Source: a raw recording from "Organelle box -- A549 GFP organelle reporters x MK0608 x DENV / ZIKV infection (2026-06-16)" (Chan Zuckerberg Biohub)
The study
Live A549 human lung adenocarcinoma cells carrying a GFP organelle marker and an mCherry virus reporter were imaged with or without infection, and with MK-0608, a chemical inhibitor that blocks viral genome replication, or its solvent DMSO. The movies with this marker cover uninfected and dengue virus (DENV) wells, each with DMSO or MK-0608.

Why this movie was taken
It is one of 16 fields of well D3 (DENV, 30 µM MK-0608), not chosen for what it shows; fields of one well may overlap. Top left: GFP-tagged G3BP1 (a stress granule marker), maximum projection that may not span the cells' whole depth. Top right: label-free phase, one plane. Bottom left: mCherry pAL40, a DENV infection sensor. From general knowledge, not the record, such sensors are anchored in the endoplasmic reticulum and move into the nucleus once cut by the viral protease. Bottom right: merge, GFP green, mCherry magenta. Spinning-disk confocal, 0.353 µm per pixel. Four frames, at 0, 6, 12 and 18 h after the first; filming began a few hours after virus was added, dose not given. Cells can move, divide or detach unseen between frames. Contrast is fixed, gamma 0.7; bright parts can saturate. Bleaching, drift and focus are uncorrected.

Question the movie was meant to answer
In DENV-exposed cells given MK-0608, do the distributions of the infection sensor and of G3BP1, and the cells themselves, change over 18 h, and if so how?

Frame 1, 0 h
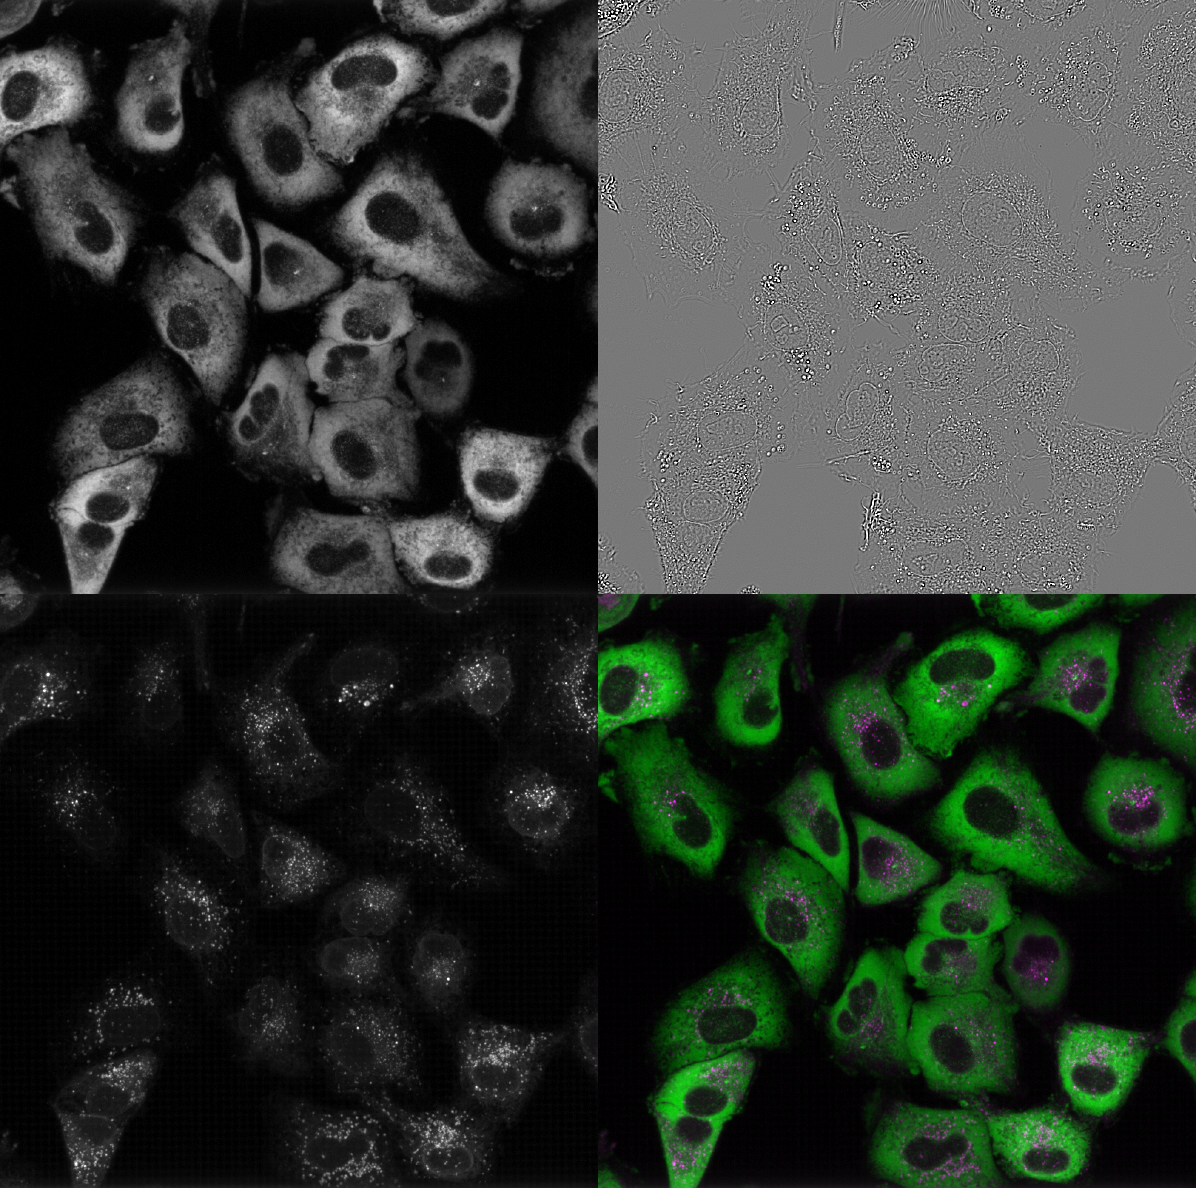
These A549 cells are an airway epithelial line facing a virus whose replication is being blocked. Dengue's positive-sense RNA is translated at the ER into a polyprotein that includes the NS2B-NS3 protease, and the polymerase NS5 then copies the genome. MK-0608, a nucleoside analogue, is known to stop flavivirus polymerases, so incoming genomes could still yield a little protease, but without amplification. Protease cutting should free the sensor to enter nuclei. G3BP1 is an RNA-binding protein that condenses with stalled mRNAs into stress granules when translation initiation is arrested.

A few hours after virus addition, the cells are spread and attached, and G3BP1 is almost entirely diffuse in the cytoplasm and excluded from nuclei. A few cells hold one or two small juxtanuclear spots, too few to indicate a stress granule response. The sensor sits mainly in perinuclear puncta, with a faint haze and nuclear rim consistent with ER. The puncta are probably mCherry accumulated in lysosomes, where it resists degradation. Most nuclei are dim; a few, including that of one low-G3BP1 cell in the central cluster, show a weak haze that may be signal from above or below. Clear sensor cleavage is therefore not evident, though this cannot tell blocked replication from cells that never took up virus. Several nuclei are indented or lobed.

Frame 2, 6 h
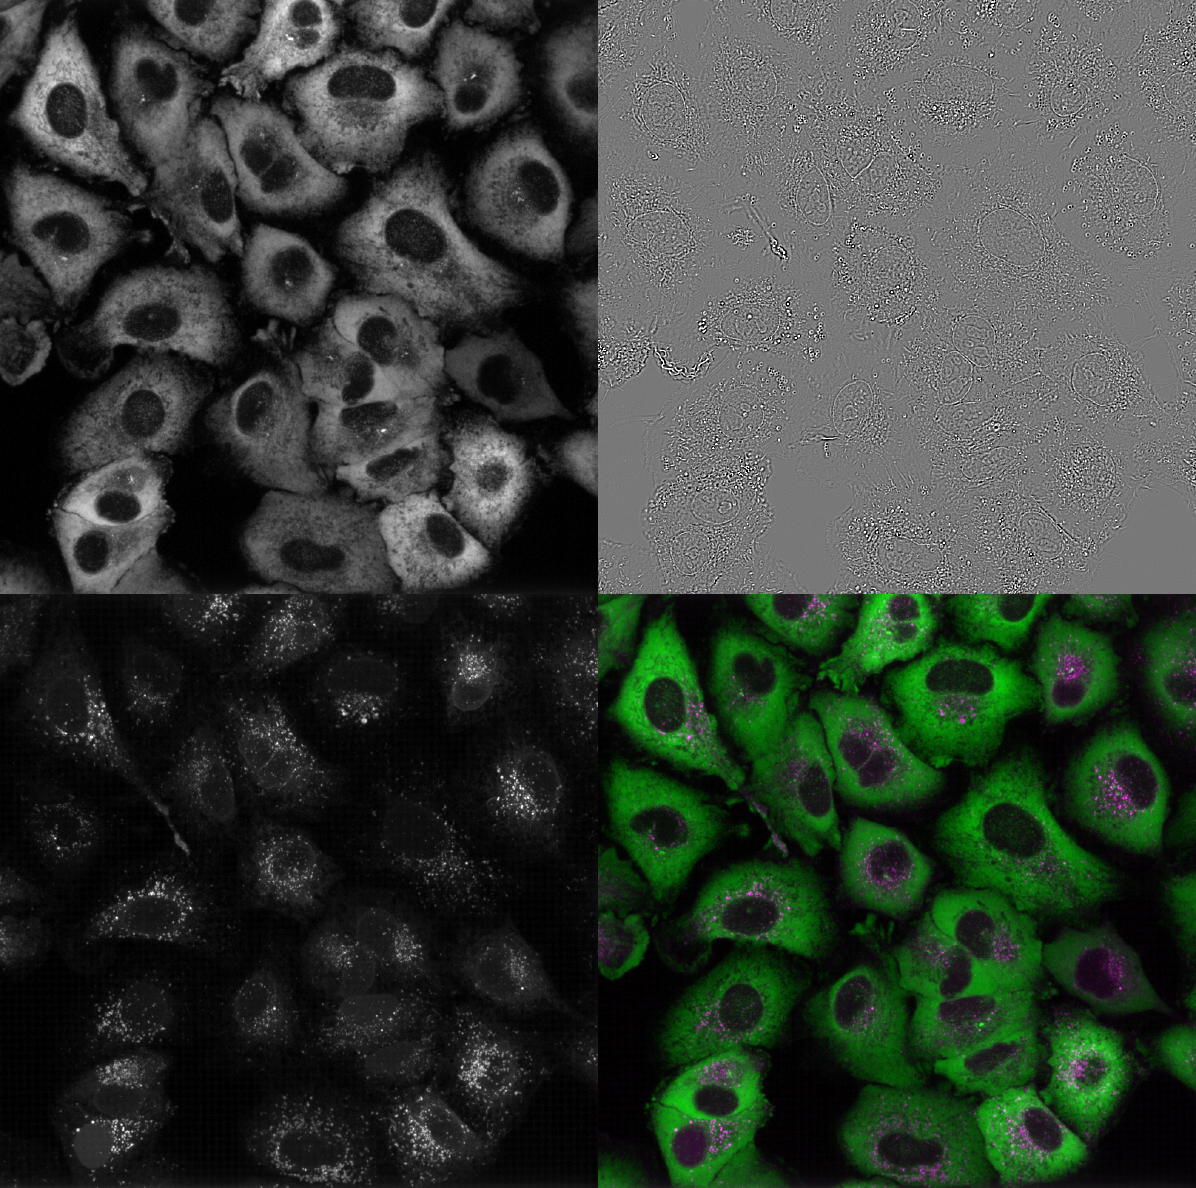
The dengue sensor has now very probably been cut in one cell. In the lower cell of the adherent pair at the field's lower left, mCherry fills the nucleus evenly, at more than twice its 0 h level, while its neighbour's nucleus is unchanged, and both keep their perinuclear puncta. Uninfected wells, with or without MK-0608, keep the sensor in puncta and ER with its nuclear rim, so leaky nuclear entry is an unlikely cause. Protease translated from incoming genomes, or replication that escaped MK-0608, could explain it. In one infected field without the drug, about one nucleus in six is already filled, so release is rarer here. The low-G3BP1 cell keeps its weak nuclear haze while it spreads, so that haze is not a new response.

G3BP1 remains diffuse in the positive cell too. The few compact juxtanuclear spots elsewhere also occur in uninfected cells and do not amount to stress granule assembly, so there is no sign of widespread translation arrest.

The cells look healthy: they have migrated, spread and closed gaps. The central cluster has an extra cell, and two flattened nuclei now lie side by side there, perhaps from an unseen division, though a neighbour could have moved in.

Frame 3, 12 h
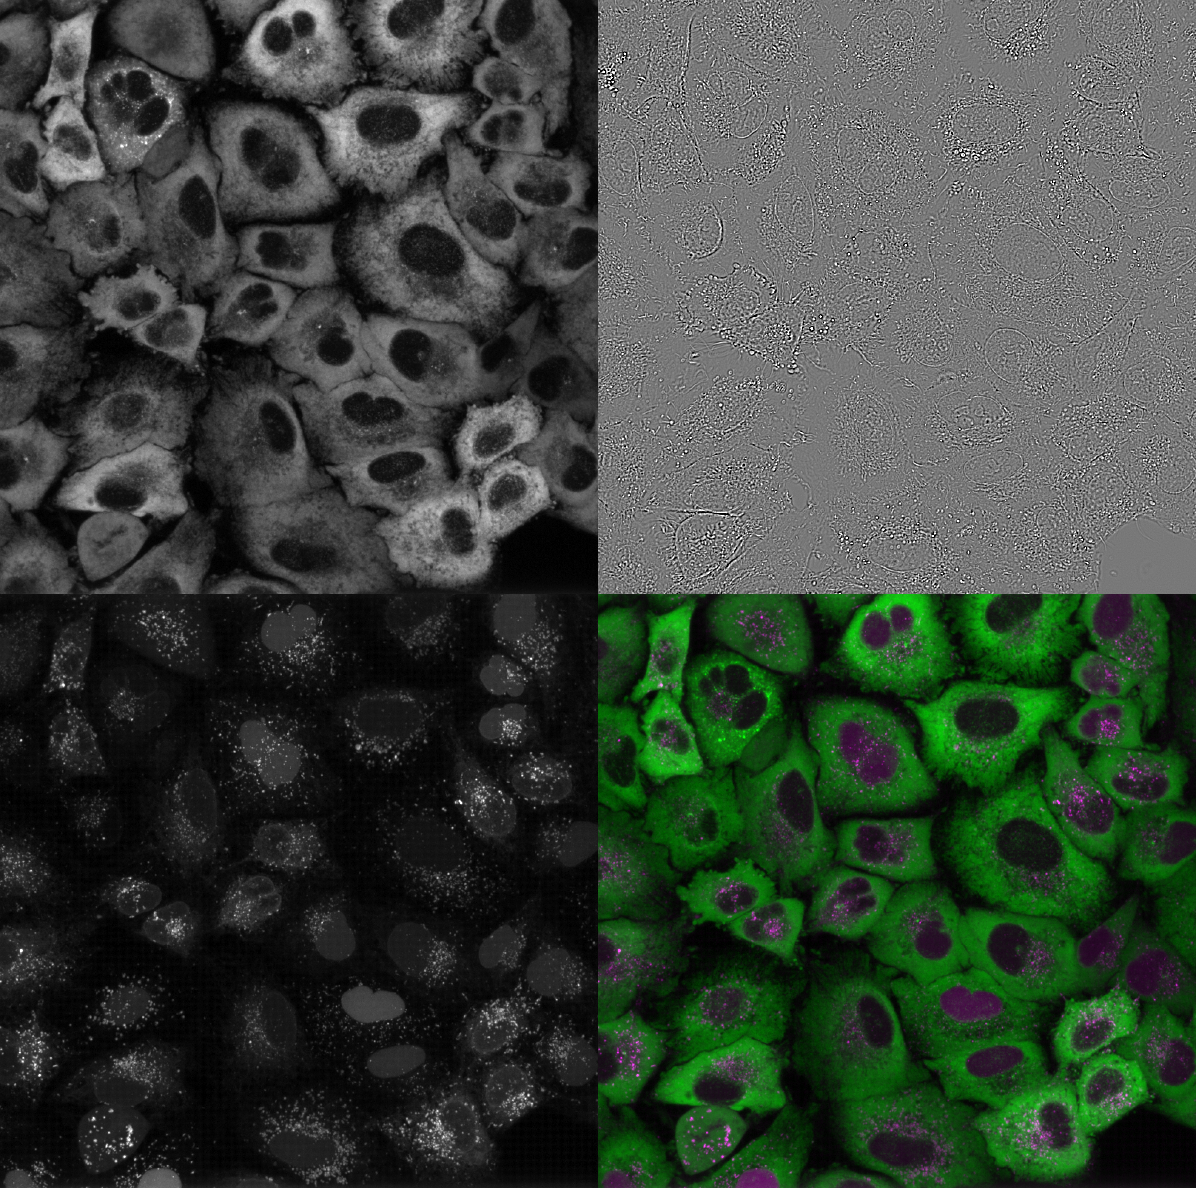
Sensor release has spread, so protease activity is building in many cells despite MK-0608: roughly a third of measurable nuclei now hold evenly spread mCherry. The brightest belongs to a cell at the lower field edge. The two flattened neighbours in the central cluster, only hazy at 6 h, are filled, the upper one brighter, and a large upper-central cell with a bilobed nucleus and a binucleate cell above it are filled to a similar degree, while the large central cell stays dim. Uninfected nuclei do not fill at this time with or without the drug, which argues against nonviral release. In one infected field without MK-0608, about two thirds are filled, consistent with delay by the drug. The patchiness fits differing viral dose or incomplete inhibition.

G3BP1 has condensed into many small stress granule-like foci in one multinucleate cell, whose nuclei show only weak sensor signal. Multinucleate uninfected cells showed no such foci, so an abnormal nucleus alone does not explain them. The strongly sensor-positive cells keep G3BP1 diffuse, in line with dengue's known suppression of stress granules (PMC5225315).

The population is denser, with small paired cells that are probably daughters. A rounded cell is in metaphase: a dark chromosome plate interrupts its G3BP1, and mCherry fills the whole cell, as expected when the nuclear envelope opens in a cell holding freed sensor. It touches the dim partner of the earlier positive pair, so it is probably the original positive cell. A domed cell beside the multinucleate one also lacks a visible nuclear boundary and may be dividing.

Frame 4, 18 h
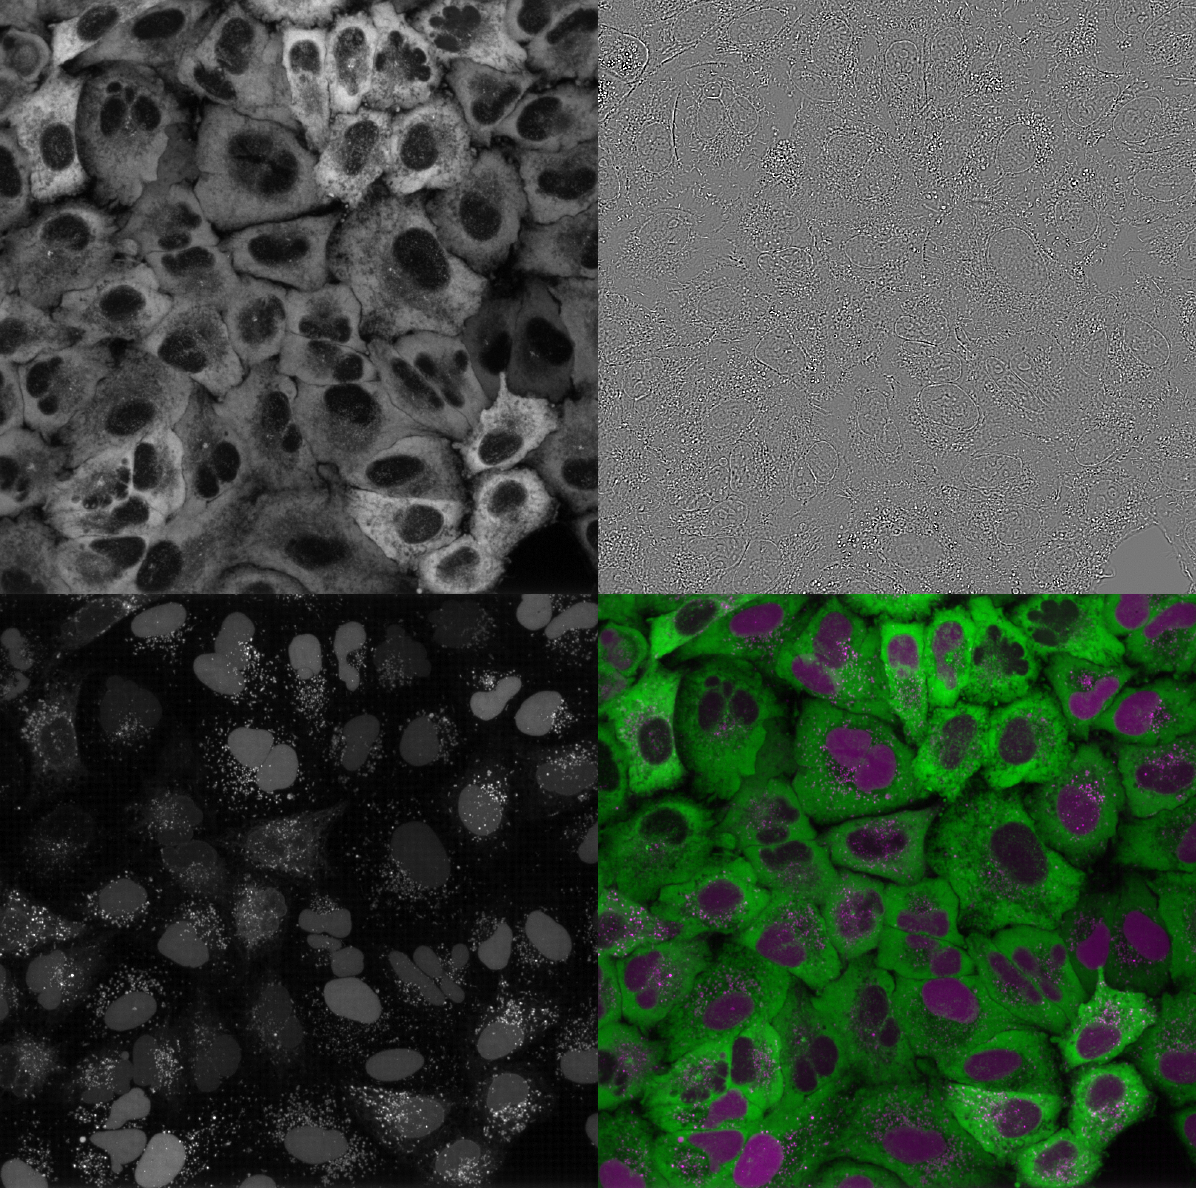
Cleaved sensor now accumulates in nuclei across much of the population, so MK-0608 has not prevented protease activity. About half of measurable nuclei are filled. The large upper-central cell with a bilobed nucleus has brightened by about two thirds, both flattened neighbours have gained, the lower by about half, and even the large central cell, dim at 12 h, has more than doubled. The source pool has shrunk at the same time: in most positive cells the ER haze and bright nuclear rim are lost while puncta persist, as expected if membrane-anchored sensor is cut but sensor already in probable lysosomes is not. A few dim-nucleus cells keep their ER haze and look uncleaved. Uninfected cells with or without MK-0608 keep rims and haze, so slow nonviral release is unlikely. Nuclei in one infected field without the drug are more often filled and brighter, so MK-0608 probably delays or weakens the response.

G3BP1's granule-like foci have largely dispersed in the multinucleate cell. Its nuclei, though dim, now hold evenly spread sensor well above its cytoplasm, so this low-expressing cell has probably released sensor too, and the transient stress may be linked to infection. Elsewhere G3BP1 stays diffuse, including in sensor-positive cells.

Cells remain attached and more crowded, so proliferation probably continues. The metaphase cell is gone, and flattened, positive cells occupy its area, compatible with completed mitosis. Several cells have multiple or lobed nuclei, but so do uninfected cells, which suggests a trait of this A549 line more than an effect of virus or drug.

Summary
A549 cells carry an ER-anchored dengue sensor that should release mCherry into the nucleus when the viral NS2B-NS3 protease cuts it, while G3BP1 condenses when translation initiation is arrested. MK-0608 should stop genome amplification but not translation of incoming genomes, so some protease could still be made. At 0 h the sensor sat in perinuclear puncta, probably lysosomal, and a faint ER haze, with mostly dim nuclei. At 6 h one cell of the lower-left pair had an evenly filled nucleus. At 12 h about a third of measurable nuclei were filled, and at 18 h about half, while the ER haze and nuclear rim faded in most positive cells and puncta persisted. G3BP1 remained diffuse and cytoplasmic, except for granule-like foci in one multinucleate cell at 12 h that had largely dispersed by 18 h. Cells spread and stayed attached, and their number roughly doubled (about 27 to 57, edge cells included), probably through division plus some immigration. A metaphase cell at 12 h, probably the first sensor-positive cell, shows that division continued.

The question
The sensor's distribution clearly changed, from puncta and ER with dim nuclei (0 h) to one filled nucleus (6 h), about a third (12 h) and half (18 h). G3BP1's distribution did not change across the population, and the 12 h foci were confined to one cell. Cells became denser without obvious widespread death, though detached cells could be missed. Uninfected fields, with MK-0608 or DMSO, did not develop evenly filled nuclei over the same 18 h, so the release is very probably due to infection, not leakage or the drug. One infected DMSO field filled earlier and more fully (about two thirds at 12 h, three quarters at 18 h), and a second field of this well resembled this one, so MK-0608 probably delays or weakens the response without abolishing it. The few fields, with one infected DMSO field, make the size of that effect uncertain. Whether the protease came from input genomes or from replication escaping the drug remains unresolved.

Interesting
1. Several cells have multilobed or multiple nuclei, some already at 0 h. Uninfected cells with or without MK-0608 have them too, so this is probably a trait of the A549 line, and neither infection nor drug is needed. Whether infection adds to it is unknown. Frequent imaging with a DNA marker, and counts in all four conditions, would test this.

2. G3BP1 foci came and went in one multinucleate cell whose dim nuclei held evenly spread sensor by 18 h. Similar or larger foci appeared in a few cells of other infected fields, with or without MK-0608, but not in the uninfected fields examined. This suggests sporadic, infection-linked stress, as dengue is known to suppress stress granules yet induce a few sporadic ones in Huh7 cells (PMC5225315). I am fairly sure of the foci and moderately sure it is the same cell. Frequent imaging, staining for eIF3 or poly(A) RNA, and cycloheximide, which dissolves true stress granules, would test this.

3. Positive cells lost the ER haze but kept puncta. The ER pool may be what the protease can reach, while sensor already delivered to probable lysosomes is protected. The loss of haze is clear; the reason is a guess. Quantifying both pools per cell, with LAMP1 labelling and a cleavage-resistant sensor, would test it.

